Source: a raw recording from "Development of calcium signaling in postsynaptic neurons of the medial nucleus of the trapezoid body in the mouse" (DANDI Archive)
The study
The medial nucleus of the trapezoid body (MNTB) is an auditory brainstem relay of glycinergic neurons, each driven by a giant glutamatergic synapse, the calyx of Held. The authors imaged calcium in brainstem slices from mice aged one day to three weeks, spanning hearing onset (about day 12), while giving receptor agonists or trains of electrical stimuli.

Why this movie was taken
It is one of many recordings made to compare receptor-driven calcium signals across ages, and was not chosen for what it shows. Here AMPA, an agonist of AMPA-type glutamate receptors, is applied to a slice from a female mouse at postnatal day 14. Drug times and dose are not recorded. Widefield GCaMP fluorescence, brighter when calcium rises. Left: fluorescence, uncorrected for bleaching. Right: change from each pixel's level in the first 40 s, roughly bleach-corrected (dark grey none, black -5.3%, white +16%). Paired light and dark edges there suggest movement; slowly darkening cells may be bleaching; horizontal bands or uniform shifts may be optical. Motion is uncorrected. 100 frames, every second raw frame, about 6 s apart, 0 to 594.8 s; pixels binned 4x4. Scale and orientation unknown; no structures are labelled.

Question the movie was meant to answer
Does fluorescence change during the recording in a way that suggests a calcium response to AMPA, and if so when and where?

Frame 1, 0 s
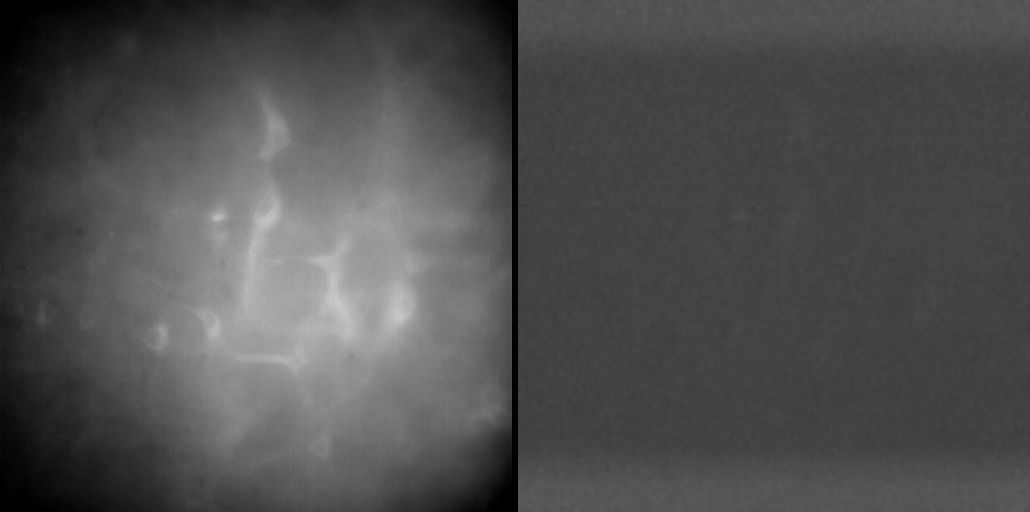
The MNTB turns well-timed excitation from the opposite cochlear nucleus into glycinergic inhibition. Its round principal neurons are each driven by a calyx of Held, whose glutamate opens AMPA receptors. Work elsewhere describes a switch over the first two postnatal weeks from slow, GluA1-rich to fast, GluA4-rich receptors that stay calcium-permeable throughout, with little GluA2 (PMC6961283). Bath AMPA could therefore raise calcium by two routes: directly through the receptors, and indirectly by depolarising the neuron and opening voltage-gated calcium channels. Extrusion and buffering would limit the rise. AMPA receptors on glia or axons could contribute too, and desensitisation could blunt a sustained response.

The slice is now at rest. GCaMP is visible in a scattered set of crescents, small rounded profiles and branching strands, some curving around dim, roughly cell-sized spaces. The strands may be neuronal processes, cytoplasm squeezed between unlabelled somata, or glia; without a label I can't assign them. The hazy glow around them is probably out-of-focus tissue expressing the sensor. Their brightness reflects expression and depth as well as calcium, so it doesn't prove activity. The change map is nearly flat over the tissue, as expected for a frame inside the baseline, and its edge bands are optical, so no cell shows a calcium event yet.

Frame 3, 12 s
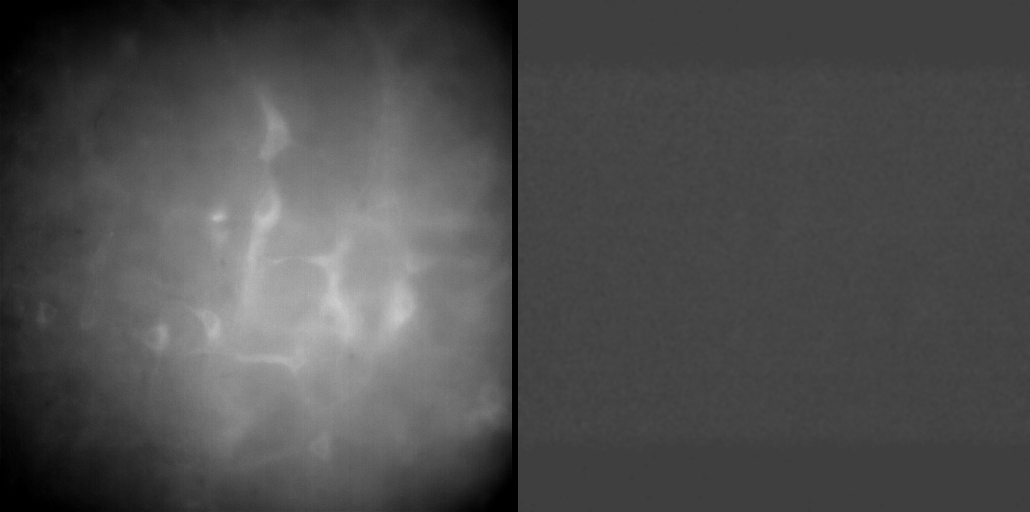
The tissue stays at rest over these 12 s: no labelled crescent, strand or rounded profile gains or loses GCaMP signal, and the change map stays flat wherever they lie. The cells are probably holding calcium low, with pumps and exchangers matching a small leak. In slices the auditory nerve input is usually cut, so sound-driven or cochlea-driven firing of the calyces would not be expected to disturb this balance.

The silence has limits. Frames about 6 s apart could miss brief transients from single spikes, and the baseline used for comparison includes these same frames, which makes slow drift here hard to see. The only shift is in the edge bands, which go from lighter to darker across the full width regardless of cells, so it is optical. This quiet stretch gives a reference against which a later AMPA response, if it comes, should stand out.

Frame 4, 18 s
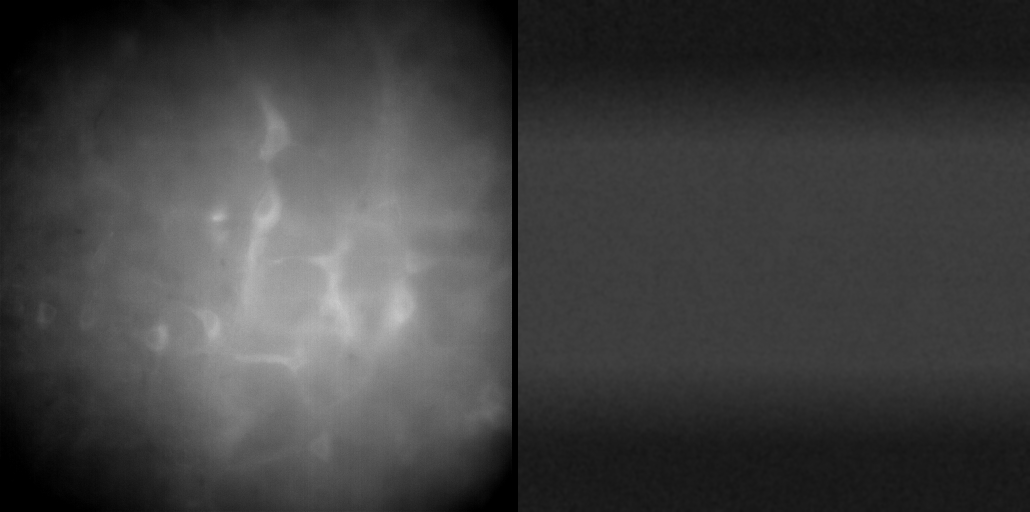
The labelled cells and processes remain at rest, with no sign of AMPA-evoked calcium entry: each crescent, strand and rounded profile keeps its GCaMP brightness and shape, and the middle of the tissue sits close to its baseline level.

The loss of roughly 3% above and below is probably optical, not a fall in calcium. It spans the full width in straight bands, crosses labelled cells and hazy background alike, and outlines no cell or process. Neurons or glia lowering their calcium would be expected to dim along their own shapes, and resting calcium usually leaves GCaMP little room to fall. An uneven change in illumination or camera exposure fits better.

The bands do limit the reading: they cover the lowest small profile and reach the uppermost crescent, so a calcium change of a few percent there could be hidden. The central cells are the more reliable place to look for the response.

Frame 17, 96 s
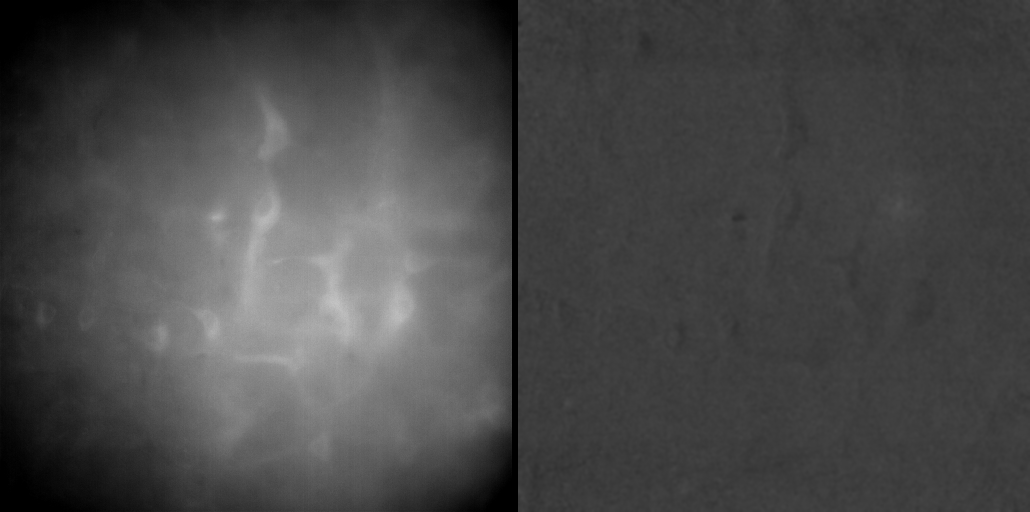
A small patch of hazy tissue, beside the end of the branching strand and bordering the dim cell-sized space, may be starting to raise its calcium. It is barely detectable at 84 s and a little clearer at 96 s, only a percent or two above baseline. It has no matching dark edge, so simple drift explains it poorly. Its soft outline would fit a cell or processes below the focal plane, perhaps depolarised by early AMPA, but spontaneous activity or a focus change remains possible and the drug time is unknown.

The sharply labelled cells show no rise. From about 60 s the small bright profile, and later the strand and its large neighbour, darken gradually, more like bleaching of in-focus GCaMP than calcium falling. Light-dark pairs along the upper crescents suggest slight tissue drift. The edge bands reversed, then faded, supporting their optical origin and making the outer cells easier to read.

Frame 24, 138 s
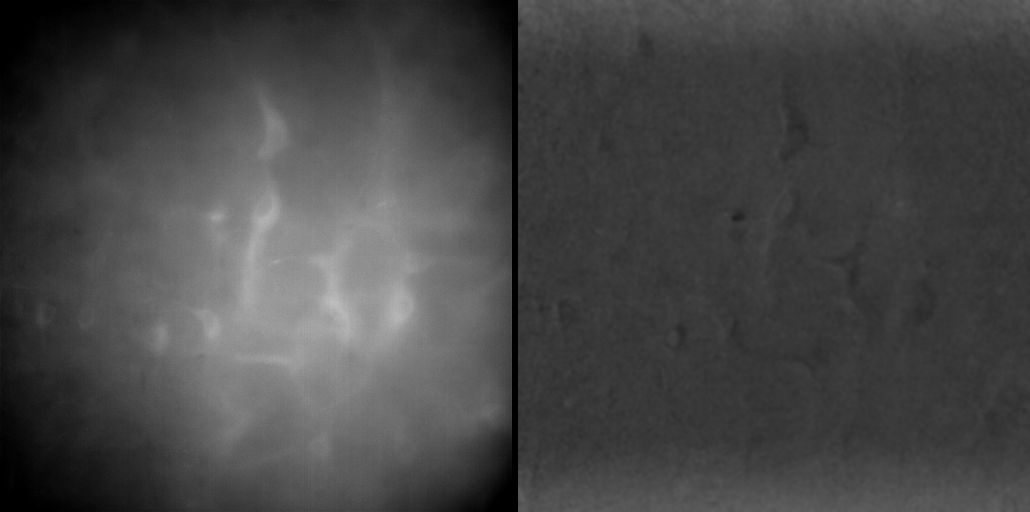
The labelled cells still show no AMPA-like calcium rise over these 42 s. The faint patch beside the branching strand stays only about 1% above its surroundings: it grows slightly to 102-114 s, holds until about 132 s and is a little weaker at 138 s, its soft halo fading more than its centre. A depolarised neuron would be expected to brighten across its soma or processes. Here a diffuse glow loses its skirt around a point, while a small speck looks slightly crisper in the raw fluorescence at that place, so I now favour a small focus shift over early AMPA, though a weak, decaying calcium signal in deeper tissue isn't excluded.

The branching strand, its large neighbour, the upper crescent and the lower horizontal strand keep dimming slowly along their own shapes. That is probably sensor bleaching faster in these in-focus structures than in the haze, with pale edges betraying some drift; a real fall in resting calcium is less likely. The deep loss above and below at 132 s reverses within one frame, so it is optical.

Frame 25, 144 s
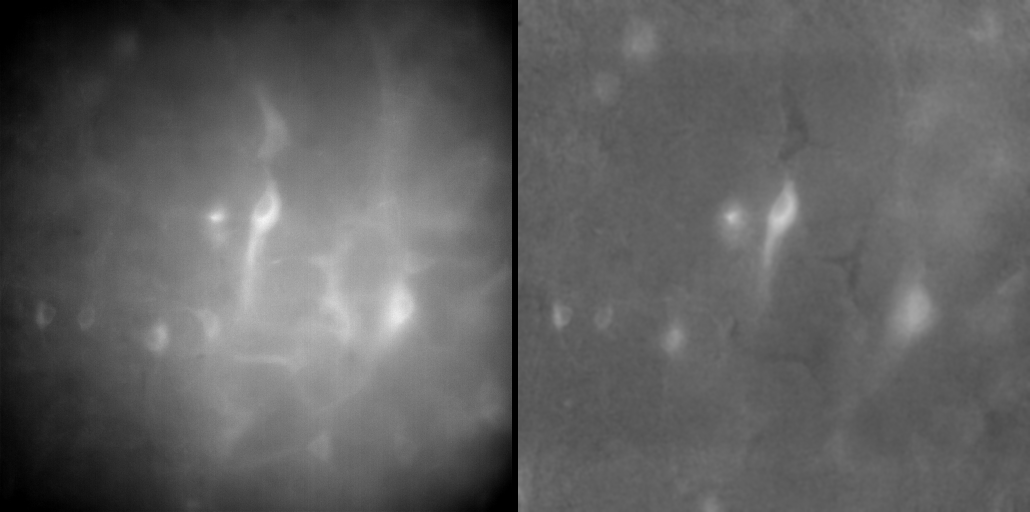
Several cells have abruptly raised their calcium within one 6 s step, the first convincing candidate for an AMPA response. The strongest is the lower crescent and its tapering strand, which rise together as one cell: a soma with a darker centre, probably the nucleus, and a process. The small bright profile, the large neighbour and the rounded profiles at the same level also brighten, reaching roughly 5-12% above baseline and filling their own outlines without paired dark edges, so movement explains this poorly. Blurred spots elsewhere are probably deeper responders.

The haze rises with them, by about 3.5% in the same step, over nearly the whole field. In the quiet frames the optical bands barely touched the centre, so this is probably calcium rising in many cells and processes out of focus, not an offset.

Near-simultaneous onset across the tissue suggests a shared drive, probably AMPA receptors passing calcium and depolarising cells enough to open voltage-gated channels; with no drug time, synchronous spontaneous activity isn't excluded.

The upper crescent, branching strand and horizontal strand gain no contrast and stay darker than their surroundings: the haze over them brightens, but they do not. They may lack enough receptors or channels, or not be neurons. The large neighbour's response supports bleaching as the cause of its earlier dimming.

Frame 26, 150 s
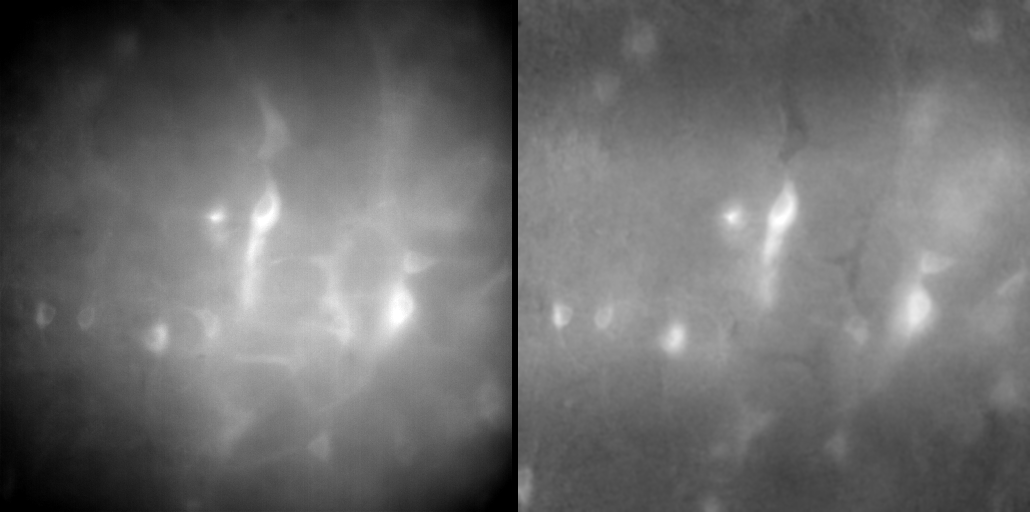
The calcium response is building and recruiting more cells, as expected if the excitatory drive is sustained. The lower crescent's soma approaches the top of the change scale, while its tapering process gains most, now bright to its far end. Calcium there probably accumulates through AMPA receptors and voltage-gated channels in the depolarised process; diffusion from the soma is possible, and 6 s sampling cannot separate them. The lower rounded profile and large neighbour strengthen too.

New responders include the small angular profile touching the large neighbour, a spot at the foot of the branching strand, and cells near the lower edge. The latter stand out although the optical band is dimming that zone and hiding its true level. The central haze, which the band leaves alone, climbs to nearly 7%, so calcium is probably rising through a large volume of out-of-focus tissue. The small bright profile has gained little beyond that haze. Staggered recruitment would fit AMPA diffusing into the slice, or differing receptor and channel densities.

The upper crescent and most of the branching strand still gain nothing beyond the haze over them.

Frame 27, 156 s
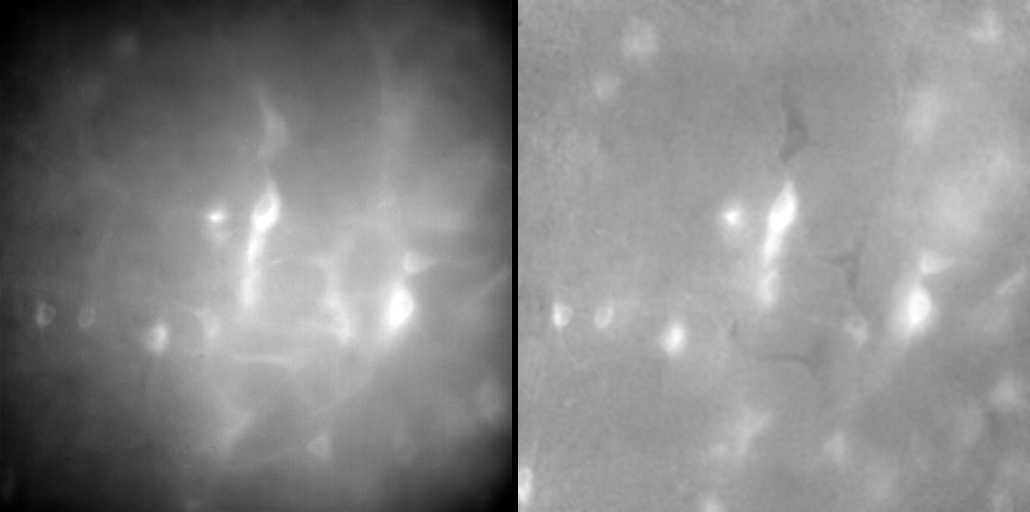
The calcium response is holding and, in the responding cells, levelling off after its abrupt start. The lower crescent's process still gains beyond its surroundings toward its far end, so calcium is probably still accumulating there. Part of its soma has reached the top of the change scale, which hides any further rise. The small bright profile and lower rounded profile gain nothing more beyond their surroundings. Influx in these cells may be approaching balance with extrusion, helped by AMPA-receptor desensitisation or calcium-channel inactivation.

No clear new cell joins. The central haze still climbs, from nearly 7% to almost 9%, so deeper cells and processes are probably still gaining calcium after the sharpest cells have slowed, as AMPA spreading into the slice would produce. The tissue above and below jumps further, to a similar level, because the optical loss there ends and uncovers a rise it had hidden. The broad angular patch near the lower edge strengthens slightly over its surroundings.

The upper crescent, most of the branching strand and the horizontal strand still lag behind their surroundings, so the in-focus response remains cell-selective.

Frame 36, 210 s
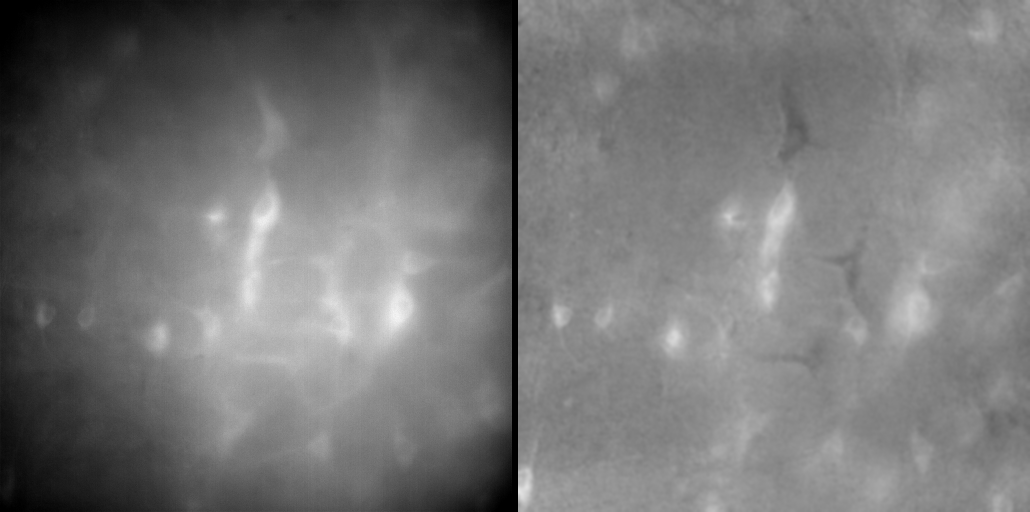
The calcium response passes its peak and declines. Most sharp cells stand out most from their surroundings at about 150-160 s, while the haze is brightest near 168 s, so deeper tissue probably peaks slightly later. Extrusion and uptake are probably now outpacing entry. The lower crescent's soma drops back within the change scale, uncovering its darker centre, and its process fades, though less at the far end. The large neighbour falls too, and the angular profile touching it loses about half its excess over its surroundings. These cells lose more than the tissue around them, so the falling background alone can't explain it.

A decline over some 40 s is much slower than GCaMP normally releases calcium, suggesting drive that wanes through AMPA washout, receptor desensitisation or calcium-channel inactivation. The rounded profiles keep more of their contrast, perhaps because they clear calcium more slowly. The haze falls with the cells, from almost 10% to about 6%, as fading calcium in out-of-focus tissue would.

A profile near the lower edge emerges late, but it also looks crisper beside a darkening patch, so tissue or focus movement could explain it. The upper crescent, branching strand and horizontal strand gained no signal beyond the haze.

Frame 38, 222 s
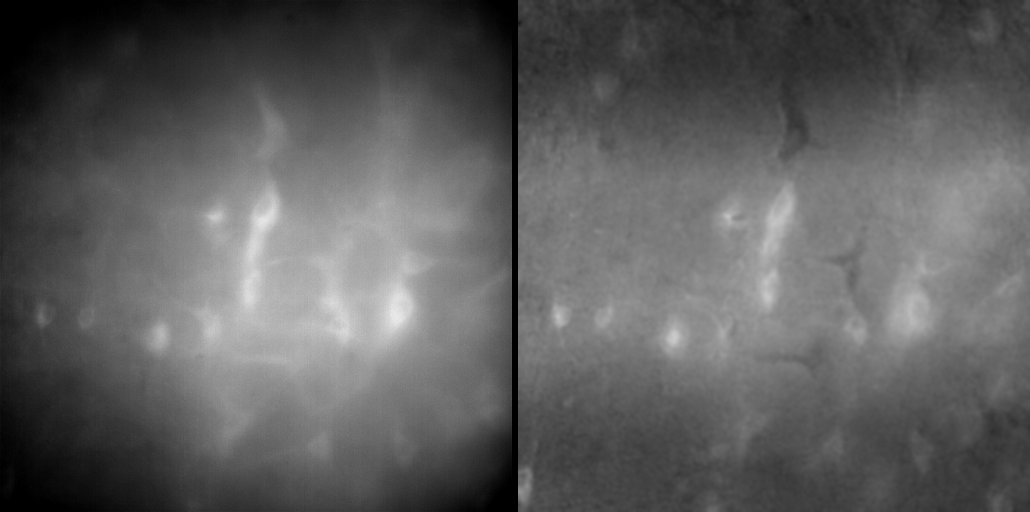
Calcium is still coming down slowly in the strongest responders, and no new cell joins. The lower crescent and its tapering process lose a little contrast against their surroundings but stay clearly above baseline. The large neighbour fades more, leaving a paler rim around a dimmer centre. That could be cytoplasm around a nucleus low in sensor, or faster bleaching in the bright core. The rounded profiles change little. Entry and clearance are therefore probably close to balance, with some AMPA-driven depolarisation persisting or cells at this age clearing a large load slowly; the frames cannot separate these.

The small bright profile now has a dark streak against its bright spot, so part of its remaining signal is probably displacement, not calcium.

The sudden loss above and below at 222 s crosses cells and haze alike in straight bands, so it is optical, and the cells near the lower edge cannot be judged as recovering from it.

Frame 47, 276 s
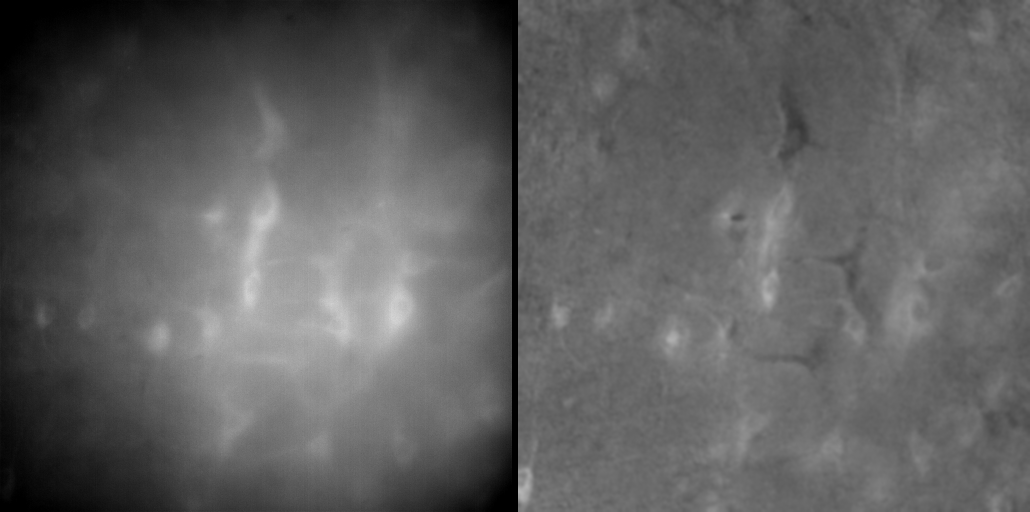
Responding cells are slowly returning toward resting calcium, with clearance still outpacing entry and no sign of renewed drive. The lower crescent's soma and the upper part of its process fade most clearly, leaving a pale soma rim, while the far end stays well above its surroundings. That end may clear calcium more slowly, but it now looks like a small ring, so it could be a separate rounded cell rather than part of the process, as I assumed. The large neighbour is down to a faint ring. The lower rounded profile persists better, so recovery differs between cells, perhaps through pump capacity, buffering or residual AMPA-driven depolarisation.

The cells near the lower edge reappear above baseline once the optical band lifts at 228 s, then fade with the others, which favours a calcium response in at least some of them. The haze declines too, though bleaching may contribute. The small bright profile's dark spot persists, so displacement or bleaching limits its reading.

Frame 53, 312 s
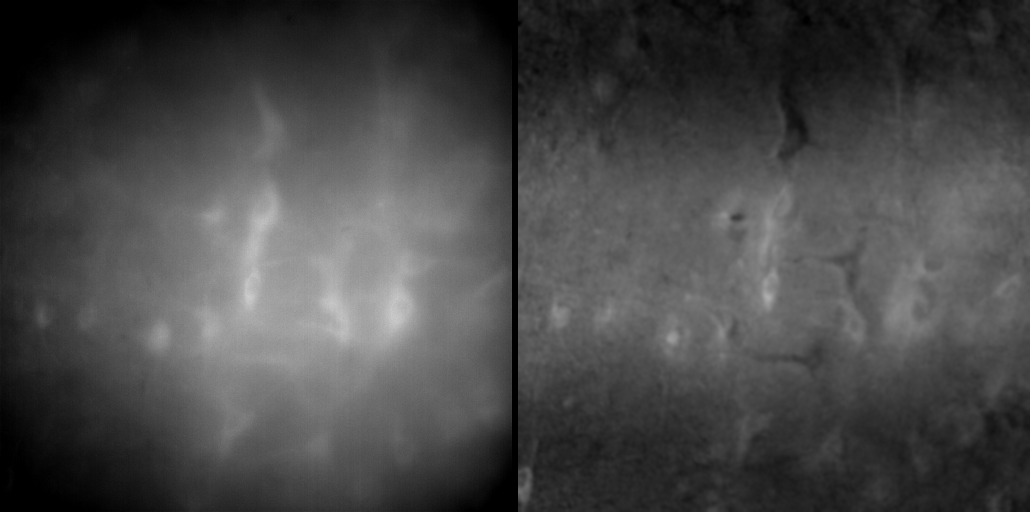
The responding cells are in a slow tail: calcium keeps falling over these 36 s, unevenly, and no cell fires up again. The lower crescent's soma loses nearly half of its remaining excess over its surroundings and the lower rounded profile about a quarter, while the ring-like far end holds nearly steady. The haze slips only from about 3.6% to 3%. So slow a tail could mean that a little AMPA-driven entry still nearly balances extrusion, or that mitochondria loaded during the peak are slowly releasing calcium, though the movie tests neither.

A residue as stable as the ring's also needn't all be calcium. It looks sharper while the soma above it blurs, so a shift in focal plane could be holding it up. The rounded profile now shows a compact bright core in a soft halo, and its neighbour keeps a paired light and dark edge, so displacement probably contributes there too.

The non-responding strands stay dark along their own shapes, consistent with bleaching plus drift. The broad losses above and below at 294 and 312 s are optical: the first is gone by 300 s, with the cells there unchanged.

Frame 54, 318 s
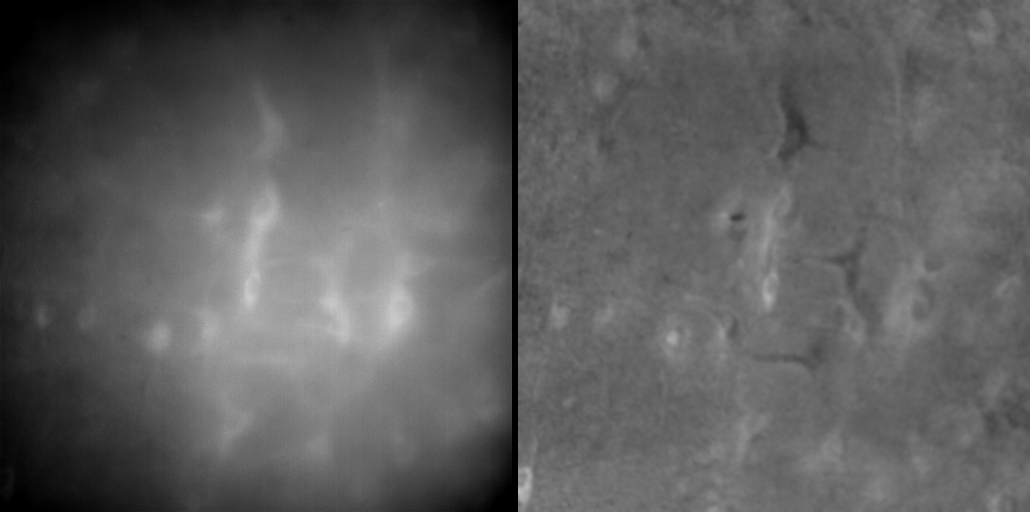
The cells' calcium does not visibly change over these 6 s. The ring-like end below the lower crescent, the rounded profile's core and the large neighbour's faint rim keep nearly the same contrast against their surroundings, so the slow tail continues without renewed drive. The losses above and below vanish in one frame while the centre stays level, across cells and haze alike, confirming an optical shift.

With the field now even, the residue is clearer: the haze itself still lies about 3% above its early level, roughly a third of its peak, and the cells' extra signal sits on top of it, including faint elevations near the lower edge. Calcium has therefore probably not fully recovered in the out-of-focus tissue either, with local differences in clearance or lingering entry adding to it in certain cells. The bleach correction is rough, so the exact height of this broad residue is uncertain.

The branching and horizontal strands both carry pale borders along their lower sides. This shared direction suggests tissue drift contributes to their darkness, so bleaching is probably not the whole explanation.

